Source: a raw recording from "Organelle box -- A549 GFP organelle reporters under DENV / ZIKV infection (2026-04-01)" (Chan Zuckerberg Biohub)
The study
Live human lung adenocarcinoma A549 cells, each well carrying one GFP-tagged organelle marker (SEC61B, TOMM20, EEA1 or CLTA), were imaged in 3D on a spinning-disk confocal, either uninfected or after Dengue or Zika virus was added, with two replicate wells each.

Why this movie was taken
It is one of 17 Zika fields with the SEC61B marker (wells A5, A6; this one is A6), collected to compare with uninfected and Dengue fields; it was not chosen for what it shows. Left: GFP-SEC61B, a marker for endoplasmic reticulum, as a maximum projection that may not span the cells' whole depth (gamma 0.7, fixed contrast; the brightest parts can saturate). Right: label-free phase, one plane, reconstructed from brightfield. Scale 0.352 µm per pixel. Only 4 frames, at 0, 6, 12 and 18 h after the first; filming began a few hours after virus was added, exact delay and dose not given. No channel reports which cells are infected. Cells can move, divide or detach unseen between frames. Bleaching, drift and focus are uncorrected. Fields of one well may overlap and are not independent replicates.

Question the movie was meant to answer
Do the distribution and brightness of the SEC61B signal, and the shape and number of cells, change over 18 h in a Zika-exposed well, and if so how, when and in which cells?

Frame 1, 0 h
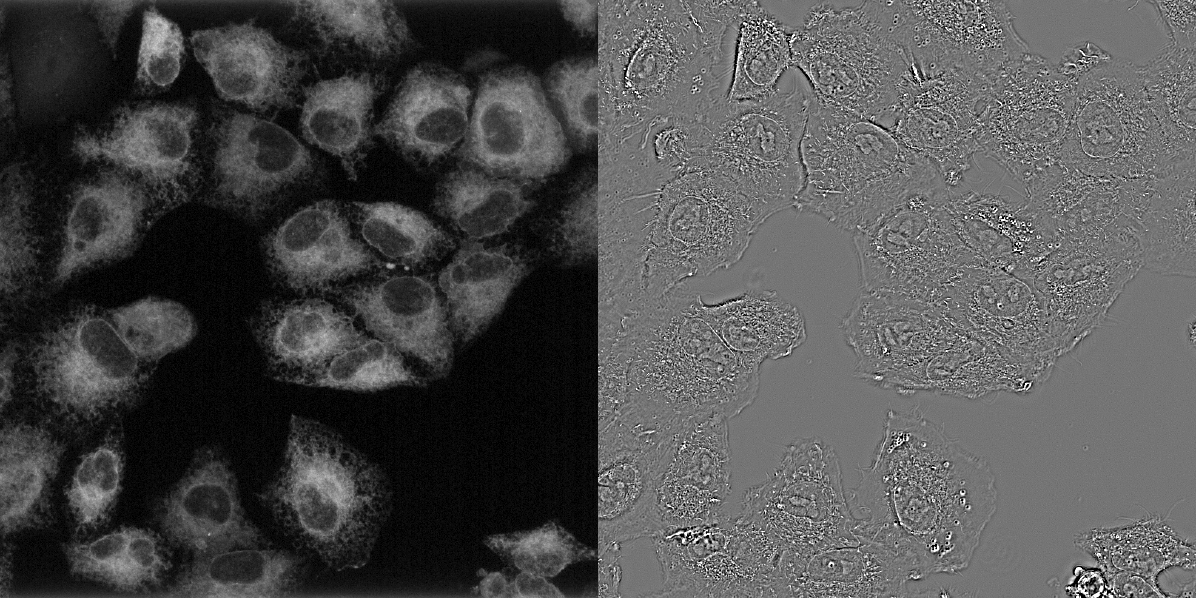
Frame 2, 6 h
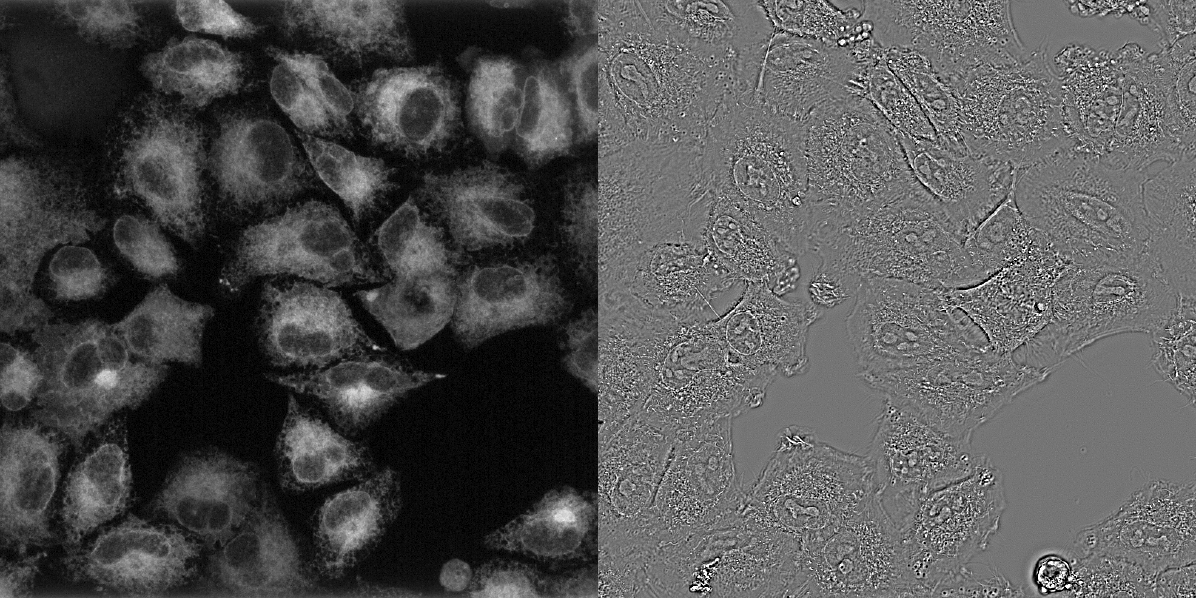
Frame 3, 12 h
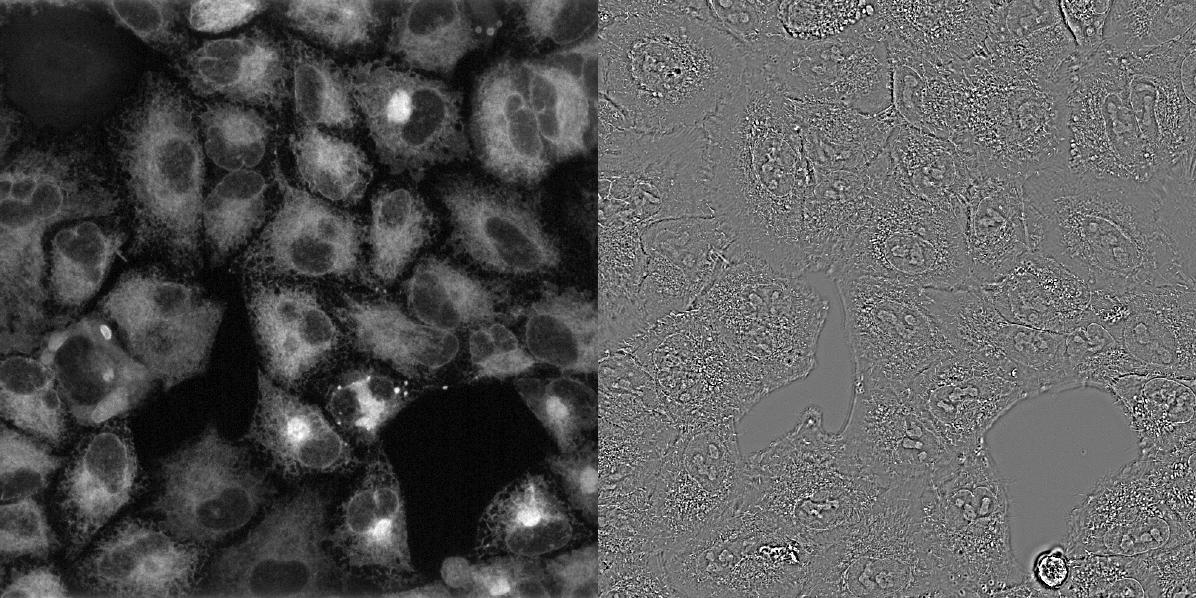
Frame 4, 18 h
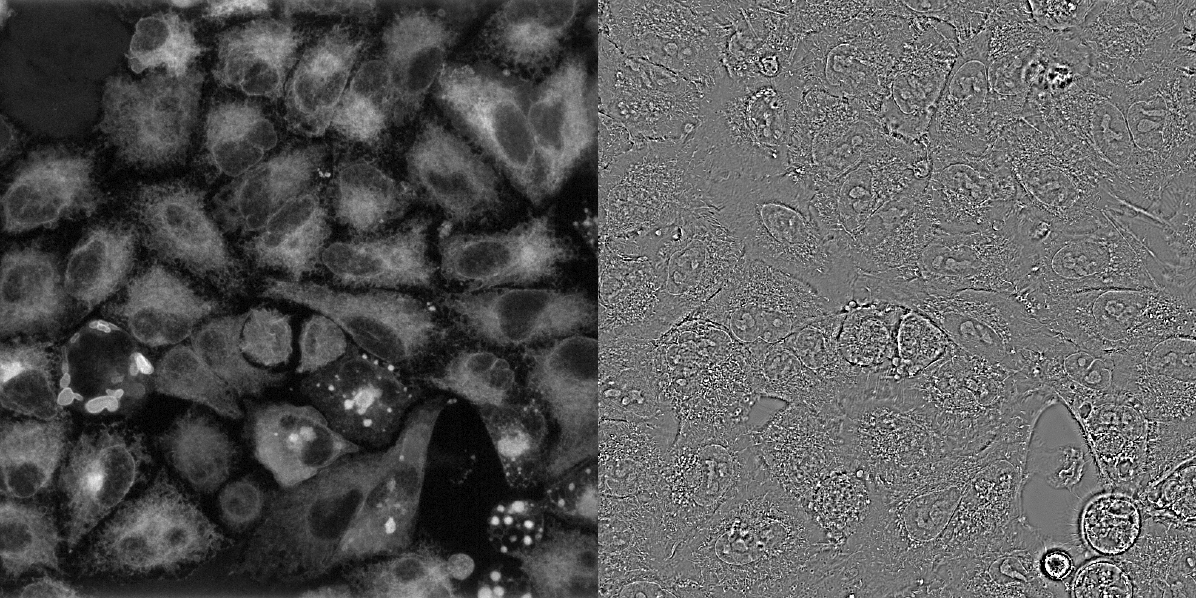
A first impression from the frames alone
ER marker collects in smooth, bright-rimmed bodies moulded along the edge of an ER-depleted cell. Seen: at 12 h a few smooth bodies, one with a bright rim, lie at the edge of a cell with diffuse marker. By 18 h they are larger and brighter, several are elongated parallel to the cell edge, and the cell interior is nearly marker-free although phase shows nucleoli and granular cytoplasm there. Known: tail-anchored ER proteins carrying weakly self-associating GFP can drive stacked or whorled smooth ER, and flaviviruses rearrange ER. Inference: the ER may have separated into stacked-membrane shells or marker-rich inclusions that are excluded from a cytoplasm still partly intact. The peripheral position is unexpected, because the earlier patch was juxtanuclear. Similar bodies in two other Zika fields and none in three uninfected fields make this more than a single odd cell. The bodies could instead belong to neighbours pressed around this cell.

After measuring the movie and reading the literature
Zika-exposed cells gather ER into peripheral rimmed bodies
In 7 cells across three Zika-exposed fields the fine ER network disappears late in filming and the ER marker is found instead in smooth, often bright-rimmed bodies near the cell edge; whether these are swollen ER sacs or packed ER membrane is not settled.

What cannot be tested comes first: no channel shows infection, no z-sections show whether the bodies are hollow, and the rim signal in the main cell is weak. What is seen is a repeated change of the ER.

In the main cell the ER is a net with a patch beside the nucleus at 6 h. At 12 h net and nuclear rim are gone, the marker is diffuse and one bright-rimmed body plus paler ones lie near the edge. At 18 h several smooth bodies ring the cell. Projected signal in hand-drawn outlines stays about level while its bright share rises from 22 to 59%, consistent with gathering of existing marker.

The dark centre is not mainly emptied cytoplasm: at 12 h it matches the nucleus in phase, and at 18 h it lies largely over nucleus-like texture.

Seven cells in 3 of 3 Zika fields, from both wells, show such bodies; 0 of 2 uninfected fields and 0 of 1 Dengue field do. A diffuse stage came first in 5 of 7; one cell could not be traced and one was not diffuse at 12 h. Counts are by eye; two automated detectors failed to separate bodies from patches.

Rims are brighter than the core in 10 of 18 bodies against 0 of 18 patches, and by a second method in 14 of 23 against 1 of 20. Against this, a laxer cut gives 21 of 23 against 11 of 20, only 2 of 5 measurements in the main cell pass, and median ratios (1.08, 1.11) are far below most simulated shells. Walls between touching bodies are bright. I favour large closed ER sacs, about even odds; packed whorls are the main rival.

Could the processing make this? A maximum projection can stack bodies from different depths, and one that misses part of a rounded cell could exaggerate depletion and distort summed signal. Gamma was undone by computation, saturation is negligible, and neither explains repeated separate bodies. Four frames cannot show how bodies form.

The record reports nothing of this and has no paper. Zika-induced ER vacuolation with paraptosis-like death is established (review opened; also; original not opened). What is left as new is the order, diffuse marker then edge-placed SEC61B bodies, which I did not find described. The existing z-stack would be the first test; a lumenal marker, viral antigen and electron microscopy would settle the rest.

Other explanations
(1) Stacked or whorled ER (OSER or stress whorls), about 30%: GFP-Sec61beta whorls up to 10 um occur under strong ER stress and flat bright interiors fit; bright-walled rings and edge position fit less well. GFP self-association as sole cause is disfavoured, not excluded, by 0 of 2 uninfected fields. (2) Blebs or surface compartments holding released marker, about 8%: edge position and diffuse stage fit; single-plane phase shows no matching blebs, but is one plane. (3) General toxicity, crowding or late death unrelated to Zika, about 6%: only three non-Zika fields opened. (4) Bodies of neighbours or overlap created by projection, about 4%: bodies also line sides facing cell-free space in several cells, but z is not available. (5) Debris, focus or saturation artefact, about 2%: sharp, repeated, almost unsaturated.

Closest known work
Nearest opened: PMC6971992, a review stating that Zika induces extensive ER-derived vacuoles and paraptosis-like death. Same: large ER-derived bodies in Zika-exposed cells. Differs: passages read do not describe edge-placed SEC61B bodies or a diffuse stage. Its primary source, Monel 2017 (PMC5470047), could not be opened. PMC9555206 and PMC7508361 (opened): Zika vacuolisation in neural progenitors and myoblasts; no peripheral Sec61 bodies in passages read. PMC10754076 (opened): live ER imaging, ER converges on perinuclear compartments, matches the 6 h patch only. PMC7708840 (opened): Sec61beta-GFP in Zika-infected U87, dense perinuclear crescent. PMC8026990 (opened): GFP-Sec61beta whorls after ER stress, no virus. PMC4673258 (opened): drug-induced ER vacuoles, PDI rings peripheral to mitochondrial vacuoles; closest layout, no virus. PMC11069511 (opened): hypotonic giant Sec61/KDEL ER vesicles. Left as new: the order network, diffuse marker, then a few edge-placed SEC61B bodies, in live Zika-exposed A549 cells.

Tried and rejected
Bright-object counter: not specific; at 18 h 44, 32, 21 hits in Zika fields but also 14 and 32 in uninfected and 36 in Dengue. Multi-threshold detector: 20, 8, 12 in Zika, 1 and 1 in uninfected, 19 in Dengue, where marked hits were mostly juxtanuclear patches; it also marked patches and granules in Zika and missed true bodies. So affected cells are counted by eye. Nuclei as a positive control for the rim test (1.02-2.24) were not usable, because bright cytoplasm surrounds them; only simulation supports the test's reading. Phase texture inside bodies (35) and patches (40) does not discriminate. Nuclear swelling not claimed: dark area depends on threshold. The claim in my first draft that 18 h bodies of the main cell are clearly hollow-like is not made. The earlier wording that marker was gathered rather than newly made is withdrawn to 'consistent with'.

